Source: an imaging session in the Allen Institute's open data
# A motor cortex neuron learns when to burst, and its neighbours report the result

For seventeen minutes, one neuron in a mouse's motor cortex controlled a water spout. Its activity pulled the spout towards the mouth, and after about six minutes it was doing the job in half the time. Yet the neuron did not clearly outdo its resting self. Its bursts were about as frequent as before the task, and they were smaller. What it gained was timing: bursts that had been scattered now came just after the tone that opened each trial.

The cells around it had their own parts. Several that were nearly silent at rest became active on trial after trial. One ignored the first five steps of the spout and responded strongly to the sixth or seventh, whether or not water followed. Another marked the start of drinking. As the controlling neuron improved, several of these neighbours weakened, while one developed a burst that it had not shown before.

## The circuit and the task

The cells lie 125 µm below the surface of primary motor cortex, in upper layer 2/3. Excitatory neurons here excite one another and receive input from sensory cortex and thalamus. In this one-year-old male mouse they carried the calcium indicator GCaMP6s, which turns a bout of spikes into a rise in fluorescence lasting a second or more. I call such a rise a burst. The experimenter picked 24 cells, which were followed at 19 frames per second through two short rest periods and then 91 trials. Activity is given in noise units, multiples of each cell's own frame-to-frame noise.

One cell, the conditioned neuron, was coupled to the spout. At the start of each trial the spout withdrew and a tone sounded, so close together that a response to the tone could be a response to either. Whenever the neuron's fluorescence exceeded a threshold, the spout advanced in steps of about 0.7 mm. Nine steps within ten seconds brought it close enough for a lick to release water. The next trial waited until the neuron was quiet. The mouse succeeded on 79 trials. The threshold was low enough that noise contributed some steps, so speed says more here than success does.

From other work, mice learn this task within tens of trials, and the conditioned neuron gains more activity than most of its neighbours (Daie and colleagues, bioRxiv 2026, PMC12991118). This session had an added feature. Every trial ended with a period set aside for stimulation with light, starting 2.3 s after water on successful trials, when the detector went dark for 1.1 to 3.4 s. The records do not say what the light was meant to stimulate. Similar dark periods during the second rest left no cell detectably more active. Because every trial had one, their contribution to the changes below is unknown.

## The conditioned neuron moves its bursts to the tone

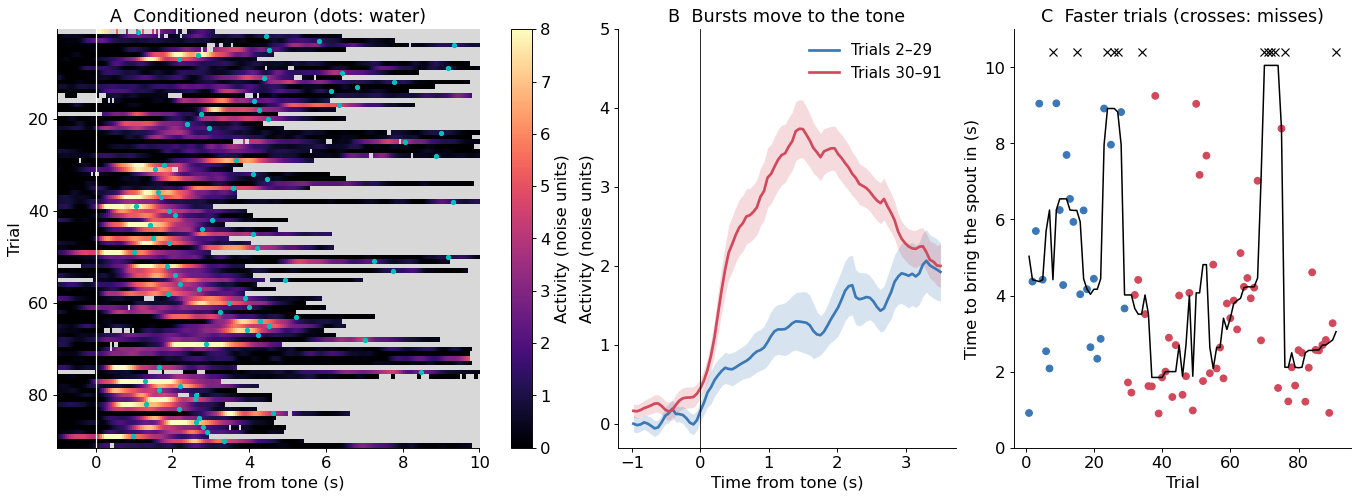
The conditioned neuron's behaviour changed most clearly around trial 30, so I call trials 2 to 29 early and the remainder late. In the figure, grey marks gaps and the time after a trial's end, shaded bands are standard errors, and the black curve is a running median.

Early on, a burst peaked within 2.5 s of the tone on 25% of trials. That is about what its resting rate would produce by chance (30%). Later, this happened on 74% of trials. Its mean response over the first two seconds grew from 1.0 to 2.8 noise units, a gain twice that of any other cell. Splitting at the clearest change flatters the gain: over plain thirds of the session, the response was 1.3, 3.0 and 2.5 units. The median time to bring in the spout fell from 6.1 s early to 2.9 s late, counting misses as ten seconds. Rewards rose from 3.8 to 5.1 per minute, although the success rate barely moved, from 82% to 89%.

Rest puts this gain in perspective. Before the task the neuron produced 8.5 bursts per minute (10 in the first rest period and 6 in the second), with a median height of 7.7 units. In the early trials it produced 5.8 per minute, at 4.4 units. In the late trials it reached 8.8 per minute and 5.9 units. Measured from the first trials, the neuron became more active. Measured from rest, it burst at an ordinary rate and with less than its former size, but placed that activity where it paid.

The apparatus is an unlikely cause. The gain appeared while the threshold was constant, and the neuron's baseline was dimming rather than brightening. The image shifted sideways by about 10 µm during trial 34, but the four preceding trials already averaged 3.7 units. Nor was the neuron simply rebounding from the dark period. These periods were shorter in late trials, but their length did not predict its next response. On 12 late trials when the tone was delayed, that response was as large as on the others (2.9 against 2.8).

The probable mechanism is that an input arriving at the start of the trial became better at recruiting the cell. A general rise in excitability fits less well, since activity just before the tone hardly changed, although the requirement for quiet limits that test. Daie and colleagues found that local connections change with this kind of learning. A simpler possibility also remains: the mouse may have found a movement that involves this neuron and learned to make it on cue.

## The new timing can lapse and return

The gain was not steadily held. The response to the tone averaged 3.3 units over trials 30 to 58, then sagged to 1.1 over trials 59 to 73. For the first eleven of these trials the neuron still burst and still earned water, but its first peak came a median of 2.3 s after the tone instead of 1.6 s. Four misses in a row followed, and on the last of them the spout moved only one step. Of five neighbours that also became active soon after the tone, two clearly sagged over the same stretch.

On trial 74 the conditioned neuron produced a full burst again. A slow success and another miss followed, and at about this point the experimenter eased the threshold slightly. Trials 77 to 90 were all successes, with a mean response of 3.7 units and a median time of 2.5 s.

This is one episode, picked out after the fact, although shuffling the late trials produces so deep a sag only about once in a hundred tries. My guess is that the circuit kept what it had learned while the drive needed to express it, perhaps attention or effort, came and went. Strong responses also turned up on a few early trials, so trial 30 is better seen as the point when they became common than as a moment of discovery.

## Rest and task favour different cells

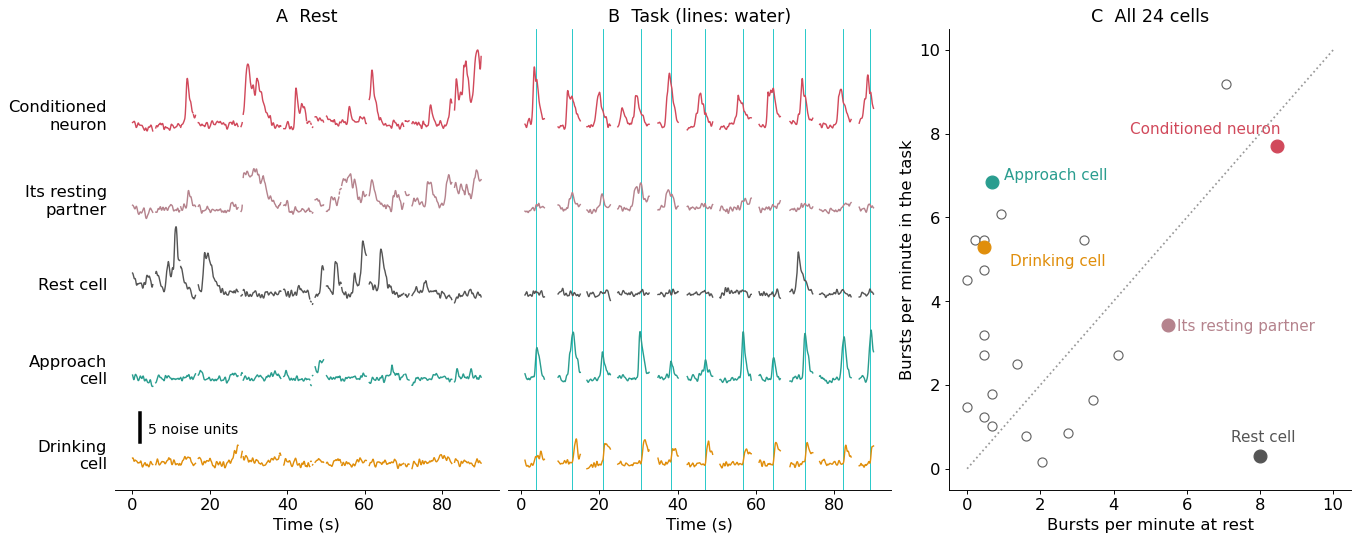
How often a cell burst at rest was a poor guide to how often it would burst in the task. Across the 24 cells the rank correlation was −0.04. This was not because the rates were unreliable: the two rest periods agreed with each other (0.63), and so did the early and late trials (0.86).

Ten cells, each below one burst per minute at rest, raised their rates more than fourfold in the task. Three cut theirs to less than a third. The most striking of these had been one of the busiest resting cells, at 8.0 bursts per minute. It fell to 0.3, with just four bursts in the entire task. It had been active less than a minute before the first trial, and two of those four bursts were full size, so it had not drifted out of focus.

The conditioned neuron also loosened its ties. At rest it rose and fell with two partners, with correlations of 0.56 and 0.66. In the task these dropped to 0.32 and 0.29. The ties were not broken: both partners gained some response to the tone, about a third as much as the conditioned neuron. Its correlations with two cells that answered the tone from early on rose, from 0.03 to 0.26 and from 0.18 to 0.37. That is weak evidence of new partners, since these values fall to 0.12 and 0.14 once the average trial pattern is removed, and the second pair had already reached 0.37 in one rest period.

Engagement therefore raised the average rate, from 2.2 to 3.5 bursts per minute, but it also changed which cells were driven. The conditioned neuron belongs to both sets. A plausible cause is a change in long-range input, with local inhibition holding down the resting cells. Different posture or fidgeting at rest could produce the same exchange, and the fractions apply only to this hand-picked sample.

## One cell detects the spout coming close

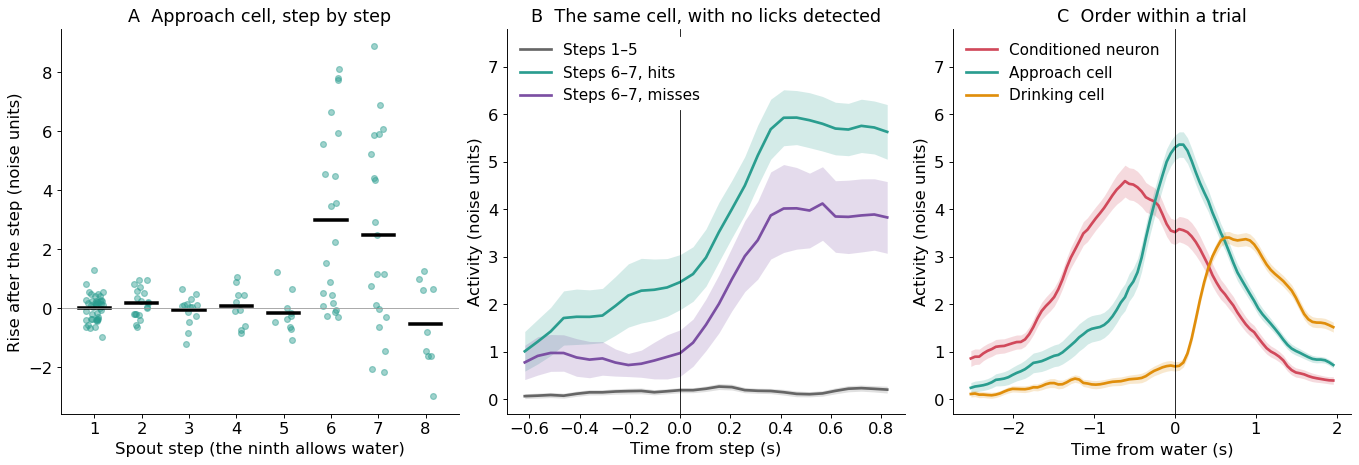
The spout often paused on its way in, which exposes the effect of single steps. One neighbour, which I call the approach cell, was indifferent to steps one to five. After 96 such steps, each followed by a pause and free of detected licks, it rose by an average of 0.02 units. After 41 sixth or seventh steps it rose by 2.8 units. A rise of more than one unit followed 3% of the distant steps and 59% of these nearer ones. The response was half complete about 0.2 s after the step.

The cell usually responded once per approach, at one of these two steps. The sixth, which completed 4.1 mm of the 6 mm journey, set off a rise of more than two units on 11 of 21 occasions. The seventh did so on 11 of 13 occasions when the cell was not yet strongly active, but on only one of seven when it was. Six other cells showed weaker versions of this preference, with rises 0.3 to 1.1 units larger for the nearer steps.

The approach cell did not need water, since it responded on trials that ended as misses (2.4 units). It was not counting time, since distant steps failed and near steps worked both early and late in a trial. It was also not following the conditioned neuron directly. That neuron's bursts were followed by 3.3 units of activity in the approach cell during trials, but by 0.2 at rest and none between trials, when they could not bring the spout in. The link between the two cells evidently runs through the moving spout.

Proximity alone was not enough. The eighth step added nothing on the nine occasions it could be isolated, though the cell was usually still active then. It was also quiet between trials, before the spout withdrew. It marks the spout's entry into a particular zone. Its step response was the same in early and late trials, at 2.8 units in both.

Touch is the likeliest cause. In the published version of this task, a pole on the spout lets the mouse sense its position with the whiskers, and whisker sensory cortex is known to project densely to part of motor cortex (Neuron 2016, PMC5196025). First contact, a step sooner or later depending on where the whiskers were held, would explain both the sudden onset and the lack of further response. The cell could instead drive or reflect a reaction to that contact, such as a reach of the tongue that falls short. Either way, news of the conditioned neuron's progress comes back to its own patch of cortex before any water does.

## Another cell marks the start of drinking

A successful trial unfolded in a regular order. The conditioned neuron peaked 0.6 s before water, the approach cell at the moment of water, and a third cell 0.7 s after it. In all, 13 of the 24 cells swung by more than 1.5 units around the reward, well beyond chance, and most of these peaked within 0.3 s of it.

The third cell, the drinking cell, was unusually dependable. It reached half its peak 0.3 s after the rewarded lick, and rose by more than one unit on 71 of 79 rewards. It did so on only one of 18 licking bouts that brought no water. Its signal had fallen by about half within two seconds, while the tongue was still working at seven licks per second.

This cell probably responds to water in the mouth or to the onset of rhythmic drinking. Most dry bouts were only one or two licks long, so the two cannot be separated. Its signal also correlated with sideways shifts of the brain of about a micrometre, as expected if drinking moves the brain. Movement is a poor explanation of the signal itself, however, because the signal faded while the shift was still growing.

## Six neighbours weaken around the reward

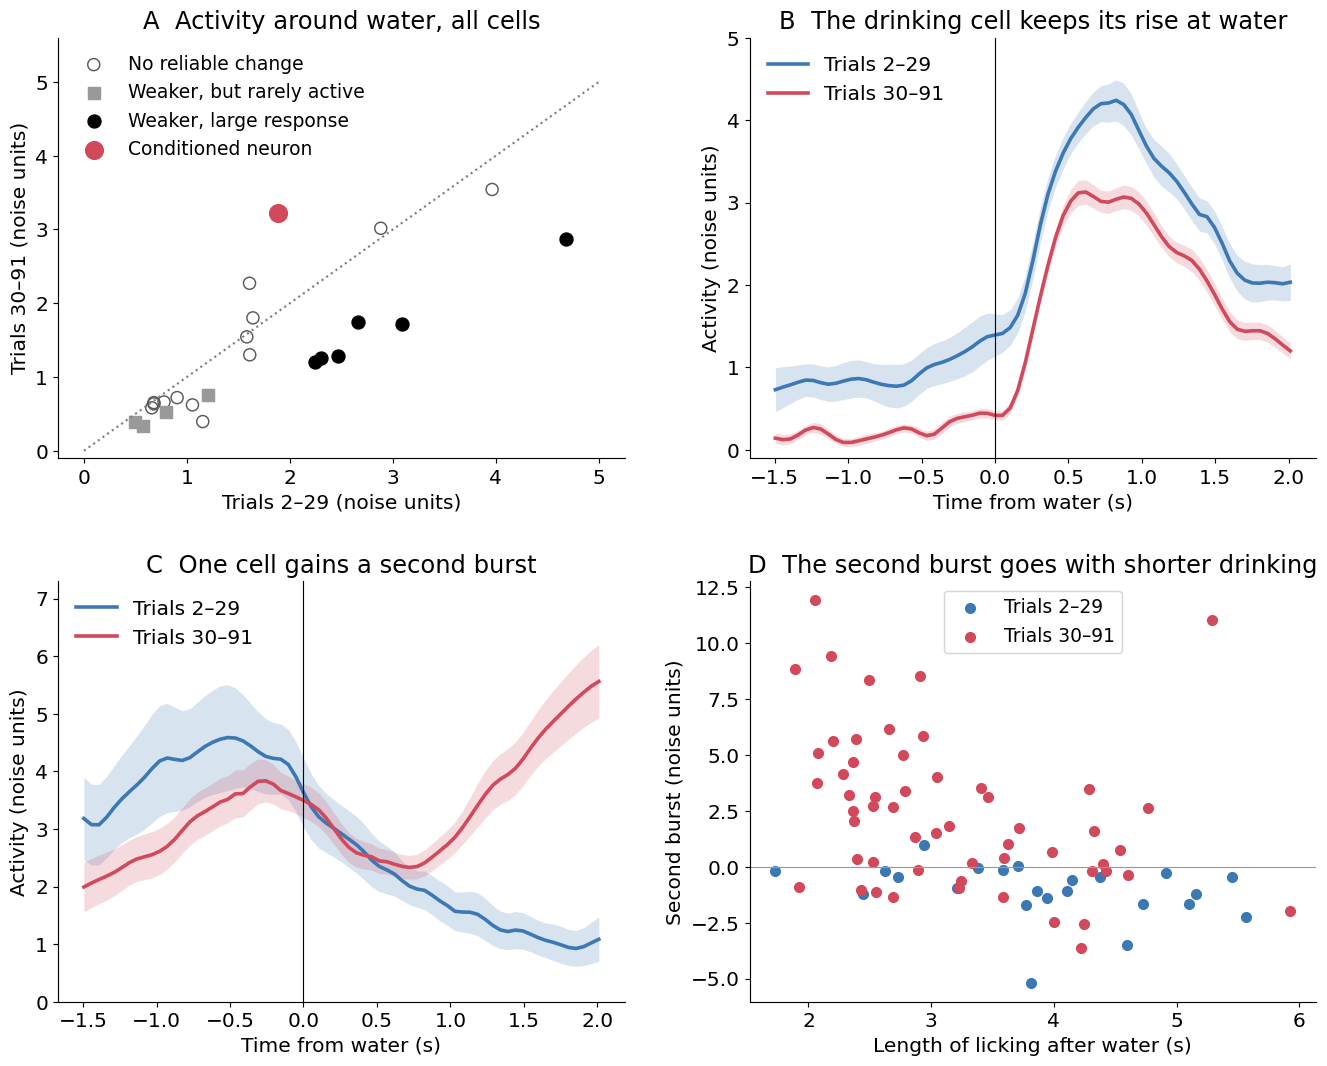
The conditioned neuron's activity around the time of water grew by 73%, as expected when a stronger burst brings the water sooner. Meanwhile the signal of 20 of its 23 neighbours fell, reliably in ten, and none reliably rose. Four of the ten burst no more than about once a minute, and their small declines probably belong to a background glow from surrounding tissue, which also weakened. The other six had large responses and lost between 35% and 47%, far more than that background explains. The drinking cell was among them, but what it lost was activity already present before the water. Its rise at the water itself barely changed, from 2.8 to 2.6 units.

Fading of the indicator is too small to explain these losses. Baseline fluorescence dropped by about 7%, and the approach cell lost only 10% of its response. The image shift in trial 34 could contribute, since one of the six dropped just then. The mouse licked just as much in the first two seconds after water, about 15 times, both early and late. What came before the water did change: the time from the sixth step to water fell from 1.3 to 0.7 s, and dry licks from 1.9 to 0.8 per trial. But four of the six cells still declined once trial length, spout speed and licking were allowed for. Among late trials, the size of these responses was unrelated to how strongly the conditioned neuron had answered the tone, which argues against direct competition.

Habituation is one explanation. In another task, motor cortex pyramidal neurons responded to a new reward and lost much of that response over a week of conditioning (eLife 2022, PMC8856656). Here the decline took minutes, and these cells began rising before the water came, so they may have been growing used to the arriving spout. Waning thirst or arousal would look the same, and one session cannot separate them from learning.

## A neighbour gains a burst that earns nothing

One cell went against this decline, at a later moment in the trial. At first it was active between tone and water, and then subsided. From trial 33 it began to produce a second burst, starting about a second after water. This burst appeared on none of 23 early rewards and on 33 of 55 late ones, most regularly before trial 70. It emerged at about the time of the image shift, but the cell's baseline did not jump and its average response to the tone was preserved. The burst could not earn anything, because the cell did not control the spout and the water had already come.

The second burst foreshadowed the end of drinking. On late trials that had it, the licking bout lasted a median of 2.7 s, against 3.6 s on those that did not. The rate of licking during the burst was the same in both cases, about seven per second. The cell was thus changing its activity before the tongue slowed. Over the session, bouts shortened from 3.9 to 2.9 s.

The cell may take part in ending one action and preparing the next. Cerebellar Purkinje cells are known to ramp before a licking bout ends (eLife 2022, PMC9075950), and such a signal could reach motor cortex through the thalamus. Against this reading, five early bouts shorter than three seconds had no second burst. An alternative is that the cell came to anticipate the stimulation period, which always began 2.3 s after water. The burst starts too early to be a response to it, but has the right timing for a prediction. Both readings are guesses.

## What this session adds

In this one mouse, only one neuron's activity was rewarded, but change was not confined to it. That neuron shifted its bursts to the tone, six neighbours weakened around the reward, and one acquired a burst during drinking. Through all this, the approach cell's response to the nearing spout changed little. A dependable signal of progress, arriving within a second or so of the activity that caused it, is the kind of feedback a circuit could use to find which cell matters. Whether this circuit used it that way is untested.

